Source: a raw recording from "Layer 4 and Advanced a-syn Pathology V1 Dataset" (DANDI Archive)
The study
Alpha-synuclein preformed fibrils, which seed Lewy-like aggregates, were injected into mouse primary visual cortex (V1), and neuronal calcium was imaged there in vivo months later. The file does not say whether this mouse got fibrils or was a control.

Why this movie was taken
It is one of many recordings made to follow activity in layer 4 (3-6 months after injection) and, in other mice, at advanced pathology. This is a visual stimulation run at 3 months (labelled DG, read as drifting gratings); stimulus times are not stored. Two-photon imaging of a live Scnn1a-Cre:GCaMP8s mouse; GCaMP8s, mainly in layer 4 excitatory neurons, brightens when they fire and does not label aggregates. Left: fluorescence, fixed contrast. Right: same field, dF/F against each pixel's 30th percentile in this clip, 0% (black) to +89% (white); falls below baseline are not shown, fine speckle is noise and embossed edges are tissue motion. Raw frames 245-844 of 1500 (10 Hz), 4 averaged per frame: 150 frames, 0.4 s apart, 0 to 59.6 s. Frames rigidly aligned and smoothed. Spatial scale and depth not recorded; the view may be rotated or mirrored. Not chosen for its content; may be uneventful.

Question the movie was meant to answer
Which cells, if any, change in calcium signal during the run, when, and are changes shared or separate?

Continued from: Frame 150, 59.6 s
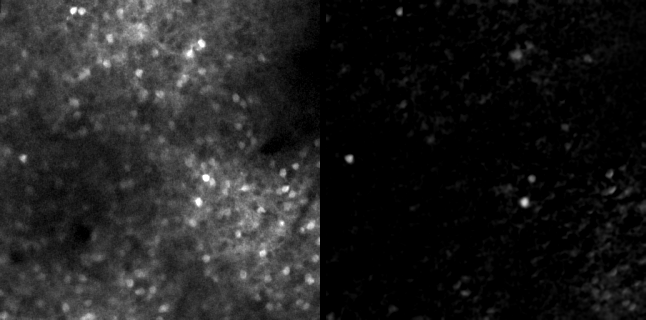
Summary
Layer 4 excitatory neurons turn thalamic and local input into spikes; calcium entry then brightens GCaMP8s, and clearance dims it. In this minute, sparse sets of neurons took turns while the diffuse neuropil signal rose and fell around them. About ten cells were clearly raised at 0.0 s; several of them returned together at about 11-13 s, before most cells quieted at 14.8 s. One top-pair cell flared at 15.2 s and stayed strong to 19.2 s; its touching partner stayed quiet then but flared at 35.2 s and was raised to about 46 s. Two neurons near the dark gap were repeatedly active between 24 and 36 s, sometimes starting together and sometimes diverging. The broadest neuropil rise, about 24%, came at 23.2 s, and another large recruitment came at 43.6-44.4 s. The longest quiet state, deepest at 50.0-50.4 s, ended when the lower patch's brightest resting soma and one top-pair cell became active. At 59.6 s only a few cells remained clearly raised.

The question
The movie answers this partly. Many neurons clearly change, in every part of the field, and their timing is neither fully shared nor fully separate. Separate timing is plain in the touching top pair, in the scattered cells that stay raised as neuropil falls around 36.8 and 41.2 s, and in the different cells raised at 0.0, 35.2 and 59.6 s. Sharing in small groups is also visible: three distant cells start together at 40.8 s, ten within 43.6-44.0 s (more than expected if each cell's timing were independent), and four at 58.4 s. The pattern of 0.0 s partly returns at 11-14 s after vanishing at 9.6 s. Movement limits the broad rises, most clearly at 43.2 and 44.8 s, when nearly half of the lower-patch somata look dark. Without stimulus times, grating responses cannot be told from spontaneous firing, and nothing here reveals aggregates or their effects.

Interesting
1. Small groups of distant cells fire together, and two neurons that flared together at 8.8 s did so again at 44.4 s. Co-active groups occur in both spontaneous and visually evoked activity in layer 2/3 of V1 (PMC8376248); similar tuning or recurrent connections could explain them here. I am fairly sure of the common onsets, less so of the repeats, and unsure of the cause. Testing: align motion-corrected traces to many grating trials and compare tuning and noise correlations.

2. Some neurons fire strongly while neuropil is low, such as a deep lower-patch neuron at 36.8 s and, separately, the patch's brightest resting soma at 53.6-55.2 s. Private drive or high excitability could explain this; a link to pathology is only a guess, although striatal fibril seeding enlarged calcium transients and raised whisking-related correlations in somatosensory cortex (PMC8643497). I am fairly sure of the dissociation. Testing: subtract local neuropil, compare fibril and control mice, then stain the same cells for phosphorylated alpha-synuclein.

3. Broad neuropil rises often come with tissue relief, but the link is only moderate, and some rises, as at 15.2 and 55.6 s, show little. Movement-related arousal could raise both, or focus shifts could mimic calcium. The opposite states of the top pair at 6.8 and 38.8 s are better explained by two neurons firing at different times, since the roles reverse. Locomotion changes V1 activity in a way that depends on visual context, in layer 4 as in layer 2/3 (PMC5030095). Testing: record running and pupil size with a calcium-independent red marker.

